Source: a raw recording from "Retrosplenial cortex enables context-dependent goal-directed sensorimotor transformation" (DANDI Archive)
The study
Thirsty head-fixed mice lick for water after a brief whisker deflection, rewarded only during one of two background noises; licking after a tone is always rewarded. The authors ask how context changes cortical activity from sensation to movement.

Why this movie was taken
It is one of many sessions, a control with a blue laser spot and probably no ChR2. Awake female mouse PB195 carries tdTomato (inferred; the file says jRGECO1a), so changes reflect blood, movement or stray light, not calcium. Widefield view of left dorsal cortex through the skull; anterior right, lateral up, midline at bottom; top right corner lies outside the brain. One dF/F panel, black -1% to white +5%, each pixel's 25th percentile subtracted; no haemodynamic or motion correction. Five raw frames are averaged per frame (0.1 s). Four 5 s trials are joined, so the picture jumps at 5, 10 and 15 s. Brown noise, whisker not rewarded. Trials: 0 s no stimulus, laser at x 72%, y 31%; 5 s whisker; 10 s tone; 15 s no stimulus; the last three with laser at a control site just off the left edge. Laser timing is uncertain; no lick responses recorded. Pixels 27.8 µm, enlarged 2x; single cells not resolved.

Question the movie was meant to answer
What brightness changes, if any, appear without a calcium signal during laser and stimulus trials, where and when?

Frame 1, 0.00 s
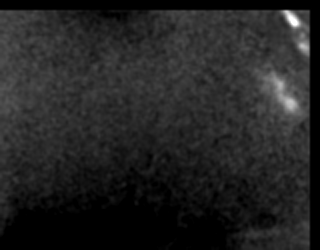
This is the left dorsal cortex of an awake mouse: retrosplenial and medial cortex along the midline, sensory areas more laterally, motor areas toward the nose, all fed by pial arteries and drained by veins, including the midline sagittal sinus. Normally a whisker deflection excites barrel cortex, activity spreads to motor areas, and context helps decide whether the mouse licks. Active neurons also make arterioles dilate, usually over one to a few seconds. Here the neurons probably carry tdTomato, whose fluorescence does not follow calcium. Blood can still dim it, because haemoglobin absorbs the excitation and emitted light, so this mouse tests what blood, movement and laser light contribute on their own.

At this moment most of the cortex sits near its baseline, a uniform dark grey, with no patch resembling a sensory response. Posterior medial cortex and the midline are black, about 1% or more below their own baseline, which fits extra blood volume there, though a small brain shift could also do it. A bright oblique streak lies at the anterolateral margin of frontal cortex, and brighter spots lie beyond it, in the corner outside the brain. Those spots hold no cortical blood, so they probably report movement or stray light, and the streak may do the same. It lies anterior to the laser target and is elongated, so it is a poor match for a round laser spot.

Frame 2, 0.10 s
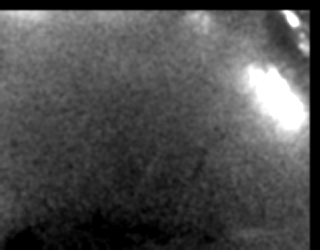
The brain or head probably moved, changing the light at the edge of frontal cortex without any neuron or vessel responding. In one 0.1 s step the oblique streak there grew into a patch above +5%, the top of the scale. Blood volume usually takes about a second or more to change, and tdTomato does not report spiking, so neither explains a jump this fast and large. The bright spots in the corner outside the brain gained almost 1% in the same step, where there is no cortex to respond. Direct laser light fits less well: the patch is elongated and anterior to the target, the target itself gains no local spot, and in another session of this mouse, recorded without a laser, the same band also exceeds the scale.

Much of the remaining cortex also rose, by almost 2% laterally and about 0.5% centrally, and the black medial zone shrank. A gradient this steep, formed in 0.1 s, suits tilt or light scattered from the edge better than a change in blood, although some venous emptying could already contribute.

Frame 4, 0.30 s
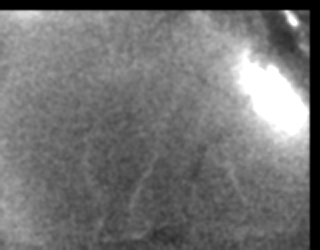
Blood is probably absorbing less light in central and medial cortex, so the steady tdTomato signal looks brighter. Lateral cortex had made most of its rise by 0.10 s, but over the next 0.2 s central cortex gains about 1%, medial cortex about 1.5% and the posterior medial spot about 3%, from below baseline to above it. Light scattered from the frontal patch should have arrived everywhere at once and weakened with distance, so it explains this later, medial part poorly.

Thin branching vessels running toward the midline now stand out brighter than nearby tissue, as expected if they narrow or hold less blood. In other awake mice, large veins draining to the sagittal sinus lose blood early when the animal starts to run, before blood rises in whisker cortex (PMC11931294). A body movement could therefore explain both the frontal jump and the pale vessels, but none is recorded. The off-brain spots have begun to dim, while the frontal patch still widens laterally, perhaps because the background rise pushes its halo past +5%. A dark vessel-like streak remains among the pale ones. No separate focus marks a sensory area.

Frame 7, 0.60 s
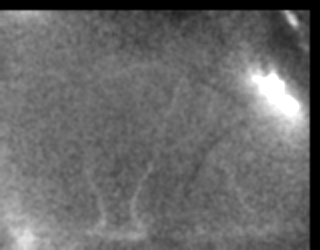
The cortex is splitting regionally, which suggests blood is being redistributed rather than changed equally everywhere. Lateral and frontal cortex, brightest of the background at 0.30 s, dims step by step by about 0.5–1%, as expected if haemoglobin there absorbs more light, while central cortex barely changes. Over the same steps, posterior medial cortex brightens by about 1%, most at a spot beside the midline. Two thin vessels and the midline segment they meet remain bright, each about 0.3% above its flanks. They have no dark edge alongside, so absorption by less blood explains them better than a sideways shift. A dark vessel-like streak lengthens toward the frontal patch, perhaps a filling vessel.

The frontal patch loses more than half its saturated area, steadily and without a sharp step, while its lateral notches stay in place, so the brain is not simply sliding. Dimming blood could pull its halo below +5%, but the loss seems too large for that alone. The off-brain spots fade over the same steps, by about 1%, so the patch and the corner probably share a cause such as the head or brain settling back.

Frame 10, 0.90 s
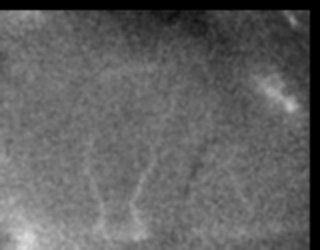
The extra light at the frontal margin is running down, most likely because the brain or head is settling back after a movement. The patch falls from beyond +5% to a brightest point near +3.5% in successive 0.1 s steps, its halo fading with it. The spots in the corner outside the brain lose another 1% or so over the same steps, and blood cannot dim them. The patch's lobes and notches hold their places, so tissue sliding past is a poor explanation, though a change of height or tilt need not move them. Neighbouring cortex changes by under about 1%, so blood absorption alone can't account for the loss.

The lateral cortex keeps darkening, to about −0.5% at its margin, while the posterior medial spot stays bright, consistent with more blood laterally than medially, though slight tilting could contribute. The thin pale vessels near the midline persist, so they probably still absorb less light than at baseline. The dark streak shortens and weakens toward the patch, weakening my filling-vessel reading.

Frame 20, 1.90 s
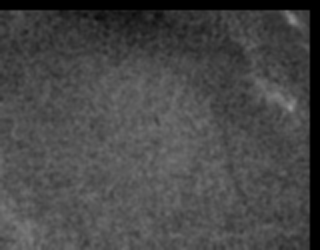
Blood is probably refilling the cortex after the earlier drop, absorbing more light and pulling the steady tdTomato signal back toward baseline. Over the second, central cortex falls by roughly half a percent, and lateral and medial cortex by about 1%. The posterior medial spot dips to just over +1% at 1.20 s, rebounds to above +2% by 1.50 s, and then declines more slowly. A dip this brief is faster than tissue blood volume usually changes, and one breath altering venous pressure or brain height could produce it.

The vessels do not refill together. A thin vessel in anterior medial cortex crosses from paler to darker than its surroundings at about 1.20 s, while the two pale vessels farther back merge into the tissue only by about 1.70 s. That order fits renewed filling that begins anteriorly, perhaps with slower or less oxygenated venous blood, though a focus change could mimic part of it. Central cortex stays a little brighter than the lateral and frontal cortex, so the change remains uneven, with no sharp sensory focus.

The frontal patch dwindles to a thin streak, much like the one at 0.00 s, which suggests a fixed vessel or bone edge sensitive to movement or filling.

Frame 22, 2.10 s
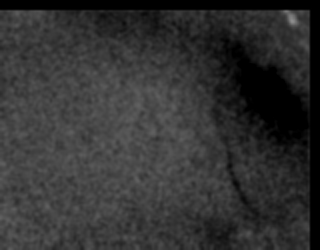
The margin of frontal cortex has lost light that was still there at 2.00 s, most likely because a slight movement changed how light leaves a fixed edge. Between 2.00 and 2.10 s, the faint streak gives way to a broad area below −1%, along the same oblique axis as the earlier bright patch and with a graded halo. Blood filling rarely acts in 0.1 s. In a session of this mouse without a laser, the same band also swings between the top and bottom of the scale within one or a few frames, so a laser switching off is not needed. The off-brain spots hardly change, however, so this movement differs from the one at 0.10 s, or affects the margin alone; a change in stray light remains possible.

One step earlier, the thin anterior medial vessel had already darkened sharply, while the posterior medial spot dimmed by more than 1% and then partly recovered. Coming before the frontal loss, this fits venous filling, with a breath perhaps adding the brief dip, and not the same light change. Central cortex is already losing about 0.2% per step, as expected if blood is spreading into the tissue too.

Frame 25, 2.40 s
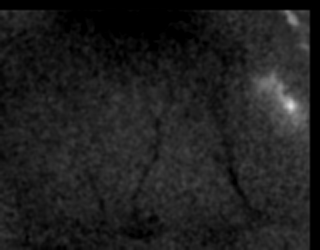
Cortical blood is probably increasing, so haemoglobin takes more of the steady tdTomato light. Central cortex falls from about +1% at 2.00 s to slightly below baseline by 2.40 s, in near-even steps, and the lateral cortex drops below −1% at its margin. Over the same steps, two more thin vessels running toward the midline turn darker than nearby tissue, joining the anterior medial one. They lie where the pale vessels were, so their reversal strengthens the venous-filling reading. A fall within about half a second is fast for neurally driven arteriole dilation; a body movement raising venous volume fits better, though slight brain motion could add to it.

The frontal margin behaves differently: its dark area widens at 2.20 s, then a bright beaded streak replaces it in one step and brightens while the surrounding cortex dims. The 2.10 s loss was therefore brief. A fixed edge whose light is altered by small movements can change sign this fast; fluctuating stray light remains possible.

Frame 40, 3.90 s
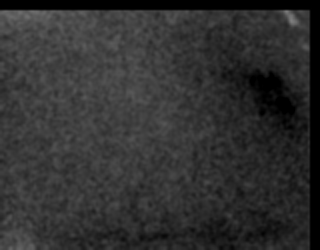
Blood is probably draining from the cortex after a peak in venous filling, letting more tdTomato light escape. The three vessels running toward the midline darken and sharpen through 2.60–2.90 s, lose about half their contrast by 3.40 s and are faint by 3.90 s, without shifting. Surrounding tissue brightens between 2.90 and 3.90 s by about 1% centrally and 1.5% in posterolateral cortex, where the earlier black zone disappears, but little medially. A dark midline band persists, so the sinus region may empty later, though slight movement could contribute. A swing over more than a second suits vessel-tone change or body movement, neither measured here. No stimulus was given, so it resembles a response without being one.

On top of this swing, the posterior medial spot dips at 2.40, 3.10 and 3.70 s. Awake head-fixed mice breathe about 2.5 times a second (PMC6893036), so slightly slower breathing could be moving blood or the brain there.

The frontal margin follows another course: its streak fades by 2.90 s, falls below −1% by 3.20 s, partly recovers by 3.60 s, then darkens again while most cortex brightens. The dark lobes roughly retrace the bright streak, supporting altered light at a fixed structure over shared blood change.

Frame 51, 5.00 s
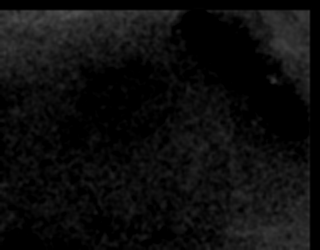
The cortex probably takes on a little blood again as the first trial ends, then the recording jumps to a new trial, so the 5.00 s darkening is not a response. From about 3.90 to 4.80 s most tissue dims by roughly half a percent and the midline band thickens, consistent with venous refilling. The posterior medial spot drops by about 1.2% between 4.60 and 4.80 s and recovers most of that by 4.90 s. Similar dips came at about 3.70 and 4.20 s, so this looks like the same breathing-like rhythm rather than lasting arteriole dilation.

The frontal band falls below −1% from 4.00 to 4.20 s, shrinks, briefly becomes a faint bright streak around 4.50 s, then darkens by 4.80 s. At 5.00 s it returns with nearly its 4.10 s outline and the same pale spot on its anterior edge, although this trial's laser sits off the brain. A bone or vessel edge whose reflected or stray light changes with movement therefore fits better than direct laser light.

Much of the cortex starts this whisker trial near or below −1%, with no identifiable barrel cortex response.

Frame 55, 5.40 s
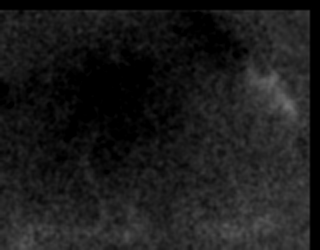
Blood is probably shifting from medial toward central cortex, because tdTomato brightens medially and dims again centrally. The midline and posterior medial cortex rise by roughly 1%, and the dark midline band is mostly gone by 5.20 s, consistent with draining veins. The broad central zone below −1% first shrinks until 5.20 s, then spreads laterally again by 5.40 s. Whisker-driven arteriole dilation could begin this early, and the zone overlaps barrel cortex. But it was already dark at 5.00 s, is broad, and resembles the unstimulated swings, so I would not call it a response. Slight brain tilt could also produce the opposing changes.

The frontal margin again changes too fast for blood: most of its dark band lifts by 5.10 s, leaving a lateral remnant. The pale edge spot brightens first, then by 5.40 s a streak extends along the old oblique axis, only about +1–2%. With this trial's laser off the brain, that supports movement-altered light at a fixed bone or vessel edge.

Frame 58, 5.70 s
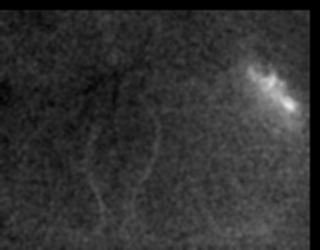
Blood is probably draining from central cortex, so haemoglobin absorbs less of the steady tdTomato light. The broad dark zone rises by at least 0.7% over 0.3 s, shrinking from its edges to thin dark branches, perhaps vessels still holding more blood. Meanwhile the two vessels running toward the midline turn about 0.3% paler than nearby tissue without shifting, as they did in the unstimulated first trial. Whisker-driven arteriole dilation would tend to keep barrel cortex dark or darken it further, so this clearing weakens that explanation. Medial cortex keeps brightening overall; the posterior medial spot goes dark only briefly, at 5.60 s, and has begun to return by 5.70 s, so the dip again looks like breathing rather than a reversal of drainage.

The frontal streak climbs stepwise from about +1–2% to near +4.5% at its brightest bead, while its beads hold their places. Its rise alongside vessel paling in two trials suggests a shared cause, perhaps body movement altering venous filling and slightly changing tissue height or tilt. The off-brain corner hardly changes, so a large head movement is unlikely.

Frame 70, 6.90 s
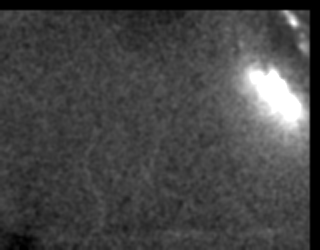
Central cortex finishes clearing, probably because blood drains and haemoglobin takes less tdTomato light. The dark zone is mostly gone by 6.30 s, while the two vessels toward the midline and the midline band grow paler, as expected if veins hold less blood. The vessels then lose roughly half their contrast by 6.70 s, which suggests gradual refilling. No bright or dark focus marks barrel cortex. The posterior medial spot blackens at 6.10 and again around 6.80 s and clears between, continuing the earlier dips at intervals of about half a second; breathing is the likeliest rhythm this fast.

The frontal streak holds and then weakens slightly until 6.70 s, but by 6.90 s it has become a saturated patch with the notched outline seen in the first trial. The spots in the corner outside the brain jump by more than 1.5% at 6.80 s, while the lateral margin darkens. No cortical vessel lies there, so an abrupt movement changing light at fixed edges is favoured, although a stray-light change remains possible. The match to the first trial's outline, with the laser now off the brain, argues that both patches arise the same way. Because the jump comes after the vessels began to fade, the shared cause I proposed at 5.70 s looks weaker.

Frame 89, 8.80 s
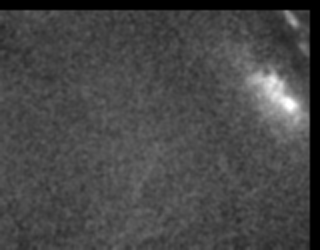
Cortical blood probably rises a little and then falls again, so tdTomato dims and recovers without any neural signal being needed. Background cortex loses roughly half a percent by 7.20 s, stays low through 7.80 s, then brightens by 8.20 s, most in central cortex. The dark lateral margin clears last, by about 8.60 s. The vessels disagree: the middle one toward the midline becomes faintly pale from 8.10 s, as expected if it empties again, while the anterior medial one stays slightly darker than its flanks almost throughout. Veins may therefore be filling unevenly. This swing of over a second suits slow vessel-tone change, and its breadth, with no focus in barrel cortex, argues against a local whisker response.

The frontal patch shrinks until 7.80 s, regrows by 8.50 s, then falls mostly below saturation by 8.80 s, while its notches stay fixed. Its rebound accompanies the background's, but its final drop does not, so blood alone cannot drive it; movement-altered light at a fixed edge still fits better. The posterior medial spot dips at 7.30, 7.90 and 8.50 s, a regular 0.6 s interval that suits slow breathing better than irregular movement.

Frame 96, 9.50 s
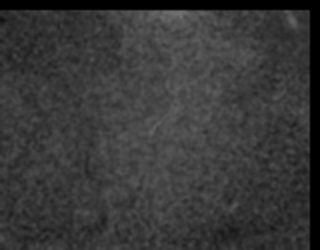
The frontal margin loses its extra light in steps over about 0.6 s, most likely because the mouse settles back from the movement suspected at 6.90 s. The patch changes little until 8.90 s, drops to about +2% by 9.20 s and merges with its surroundings by 9.50 s, without sliding across the tissue. The spots outside the brain fade with it, one almost completely. The patch and those spots brightened together at 6.90 s and now dim together, which favours a shared mechanical or stray-light cause over local blood filling. Neighbouring cortex changes by less than about 1%.

Blood may also be moving regionally, since medial frontal and posterolateral cortex dim slightly while a band of central cortex stays brighter and a lateral-margin spot brightens from 9.30 s. The short dark line posteriorly at 9.50 s follows the posterior vessel that was pale in this trial and has darkened gradually since about 9.00 s, so that vein is probably refilling; the thin pale line in central cortex remains unexplained. The posterior medial spot blackens again at 8.90 s and clears by 9.20 s, on the same half-second rhythm. No focus suggests a late barrel cortex response.

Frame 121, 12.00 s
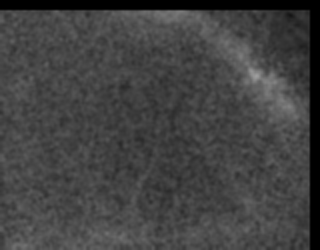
Blood probably drains from central cortex during the tone trial, letting more tdTomato light escape. At 10.30 s, soon after the cut to this trial, a broad zone from central to frontal cortex is dark. By 10.80 s it has risen by roughly 1%, and two vessels toward the midline have turned paler than nearby tissue. This time they are the middle and the anterior one, with the posterior one paling less, so the pair differs from that of the whisker trial. They peak near 11.10 s; the anterior one has largely faded by 12.00 s and the middle one by about half, suggesting refilling. The whisker trial and the unstimulated one showed similar swings, so I would not call this a tone response.

The frontal band and a patch on the lateral margin trade places: the patch is brightest when the band is below −1%, at 9.90 and 11.20 s, and weakens as the band brightens again. The spots outside the brain turn dark with the band both times. This recurs across both trials, first before the tone trial, so it favours head or brain tilt over auditory activation. Licking could cause it, but none was recorded. The vessels stay pale while the band turns dark, arguing further against the shared cause I proposed at 5.70 s.

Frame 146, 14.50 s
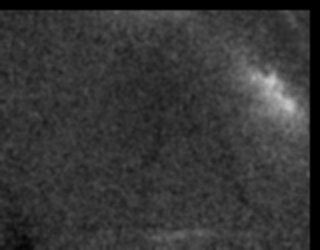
Blood probably refills the cortex late in the tone trial, absorbing more tdTomato light. Central cortex dims through 12.80 s, most of the cortex partly recovers by 13.70 s, then background tissue loses roughly half a percent by 14.50 s. The pale middle vessel fades, and short dark vessel segments appear in central and anterior medial cortex, consistent with venous filling. At 12.40 s, though, that vessel has a short dark line beside it, as a slight sideways shift would produce. No focus suggests auditory activation.

The spots outside the brain brighten by about 1% at 12.20 s, and the frontal band then jumps to near +5% by 12.40 s, stays bright until 14.40 s and begins to dim with its beads fixed. Movement-altered light at a fixed edge fits its rise; blood may contribute to the final dimming. The lateral patch also brightens briefly at 13.70 s while the band is bright, so the two do not always trade places.

The posterior medial spot dips at about 12.20, 12.50, 13.00, 13.50 and 14.10 s and recovers each time, to above +0.5% by 14.20 s, before dimming again at 14.50 s. That repetition points to breathing acting on the sinus region rather than to sustained local filling.

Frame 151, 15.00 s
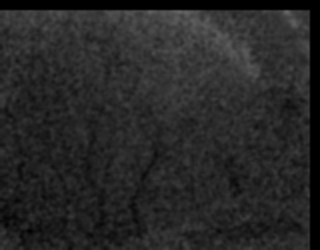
The frontal margin loses most of its extra light in one 0.1 s step, far too fast for blood filling, so movement-altered light at a fixed edge remains the best explanation. Between 14.50 and 14.60 s the streak drops from near +4% to a small remnant, fades further by 14.80 s, then partly regrows along the same axis. The spots outside the brain hold steady, so only the margin seems affected. The posterior medial spot deepens at 14.60 s and mostly clears by 14.80 s, one more dip in the breathing-like series.

Blood is probably draining slightly from central cortex, which brightens by almost half a percent by 14.90 s as the short dark vessel segments fade; the refilling did not continue.

At 15.00 s the unstimulated trial begins, so the darker medial and posterior cortex is a difference between trials, not a response. The middle vessel toward the midline is sharply dark and the posterior one less so, consistent with fuller veins at this trial's start. Faint extra light now lies farther laterally along the oblique edge, perhaps because the head sits differently.

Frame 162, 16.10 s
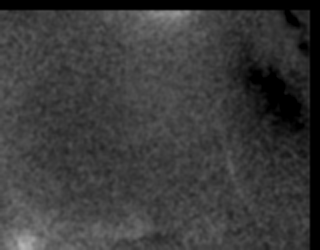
Blood is probably draining from the cortex with no stimulus given, so haemoglobin absorbs less of the steady tdTomato light. Two vessels toward the midline, dark at 15.20 s, fade by 15.70 s, while most background tissue rises by roughly 0.5–1% by 16.10 s. By then the anterior medial vessel is a thin pale line, which fits emptier veins. Central and posterior cortex lags slightly, but no focus stands out. Similar swings came with whisker, tone and nothing, which strengthens the view that they are ongoing vascular or movement-linked changes.

The frontal margin goes the other way: its streak fades by 15.40 s, an oblique area falls below −1% at 15.60 s, partly recovers, then deepens abruptly by 16.10 s. The spots outside the brain fall by about 0.6% in that last step while the lateral margin patch brightens, so movement such as tilt, changing light at fixed edges, remains likelier than local blood filling. The posterior medial spot dips at 15.50 and 16.00 s and returns within 0.1–0.2 s each time, keeping the half-second, breathing-like rhythm.

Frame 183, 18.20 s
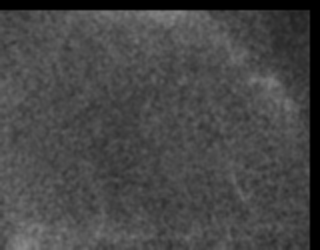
The cortex probably gains a little blood and then loses it, still with no stimulus. Background tissue dims by up to half a percent by 16.40 s, stays low through about 17.20 s, then brightens by 17.80 s, when haemoglobin would be absorbing less tdTomato light. The anterior medial vessel instead stays pale throughout, reaching about 0.3% above its flanks from 17.20 to 17.80 s before partly fading, and a fainter pale line appears in posterior cortex. Veins may thus have stayed relatively empty while finer vessels in the tissue filled. The pale line has no dark border, so a sideways shift is a poor explanation.

The posterior medial spot dips at 16.50, 17.00, 17.60 and 18.00 s, about twice a second, and medial cortex dips with it. Breathing could do this by changing venous pressure near the sagittal sinus or by lifting the brain slightly.

The frontal dark area lifts over more than a second, then gives way to a faint bright band by 17.80 s. This slower return could include blood draining, but the dark spots outside the brain recover over the same period, where cortical blood cannot be the cause. Movement-altered stray light therefore remains likelier. The lateral patch weakens as the dark area lifts, consistent with tilt, but both regions are bright at 18.20 s, so tilt alone is not enough.

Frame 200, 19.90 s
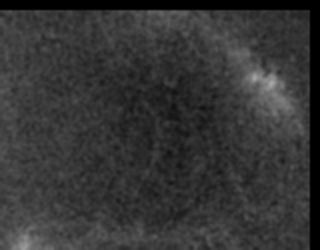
Central cortex is probably filling with blood again with no stimulus, so haemoglobin takes more of the steady tdTomato light. A broad zone starts to dim by 18.80 s and spreads medially, losing roughly 0.5–1% by 19.90 s. That pace suits slow vessel dilation, and a lamp change is unlikely because the off-brain corner stays within about 0.2%. Similar dark zones appeared in the whisker and tone trials, so a local-looking dimming here is not evidence of a sensory response. The anterior medial vessel fades gradually into the tissue, mostly by about 19.20 s, as expected if it refills. The middle vessel does the opposite, turning pale after 19.20 s while the tissue around it darkens, so it may hold less blood than its surroundings.

The frontal edge brightens over about a second to roughly +3%, its beads fixed, while the lateral patch weakens. Slow tilt at a fixed edge fits better than the abrupt movements I proposed earlier. The posterior medial spot keeps dipping at 18.60, 19.10 and 19.60 s, a regular half-second beat that fits breathing better than chance movement.

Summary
Cortical neurons here probably carry tdTomato, whose fluorescence ignores calcium, so haemoglobin, movement and stray light can change brightness without reporting spiking. Background cortex repeatedly swung by about 0.5–1%, and by 2–3% laterally and medially in the first half second, over a fraction of a second to about two seconds. Brightening at 0.30 s, dimming by 2.40 s and recovery by 3.90 s came with no stimulus. Vessels running toward the midline turned pale, dark, then faint in that trial, as expected if veins empty and refill. Central cortex was dark around 5.40 s and cleared by 6.30 s, rose between 10.30 and 10.80 s, and dimmed again by 19.90 s.

A faster rhythm rode on these swings. The posterior medial spot, the midline and the medial ends of the vessels dipped together 1.7–1.9 times a second in all four trials, most clearly from about 2 s on. Breathing is the likely source; awake head-fixed mice breathe nominally at 2.5 Hz (PMC6893036).

The frontal band changed faster and further than background cortex, beyond +5% at 0.10 and 6.90 s and below −1% at 2.10, 11.20 and 16.10 s. It follows an arc beside the off-brain corner, so it probably marks the brain or bone edge. Spots outside the brain jumped near many of its changes (0.10, 6.80, 9.80, 12.20, 16.10 s), though not all, which favours movement altering its light.

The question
The movie answers this partly. Without a likely calcium signal, four kinds of change appear: broad background swings and vessel reversals (0.30–3.90 s), a dark central zone (5.40, 19.90 s), a breathing-like rhythm in medial cortex, and large, fast changes at the frontal edge. Similar background swings occur in the whisker, tone and no-stimulus trials; early in the whisker and tone trials, barrel and auditory cortex stayed within about 0.2% of their surroundings. No round spot appears at the first trial's laser target. Other sessions of these tdTomato mice show no clear spot at their known targets either, so its absence cannot time the laser. The frontal patch recurs at 6.90 s with the laser off the brain, and in a session of this mouse without a laser, so it is not evidence of direct laser light. With one trial per condition and uncertain laser timing, small evoked or laser effects cannot be excluded.

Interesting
1. Vessels toward the midline reverse contrast, pale at 0.30 s and dark by 2.90 s. The anterior one turned dark about half a second before the others, and at 16.80–17.80 s it stayed pale while tissue was dim. Running makes large draining veins lose blood early in other mice (PMC11931294), so body movement could start such cycles. Confidence is moderate for blood, low for separate schedules. Two-wavelength reflectance imaging with motion correction could test this.

2. Central cortex darkens while the midline and posterior medial cortex are brighter, at 5.40 and 19.90 s, with and without a stimulus. Arousal or body movement may shift blood between regions, though tilt could do it. Confidence is low to moderate. Pupil, body video and haemoglobin imaging over many no-stimulus trials would help.

3. The posterior medial spot dips at near-regular intervals of about 0.5–0.6 s. Breathing might change venous pressure in the sinus or move the brain. An aliased heartbeat is less likely, because the same mouse shows 1.5–1.8 Hz when frames are averaged over 0.15 s, and averaging should strongly weaken a heartbeat. Confidence is high for the rhythm, moderate for breathing. Unaveraged frames could be compared with respiration and ECG.

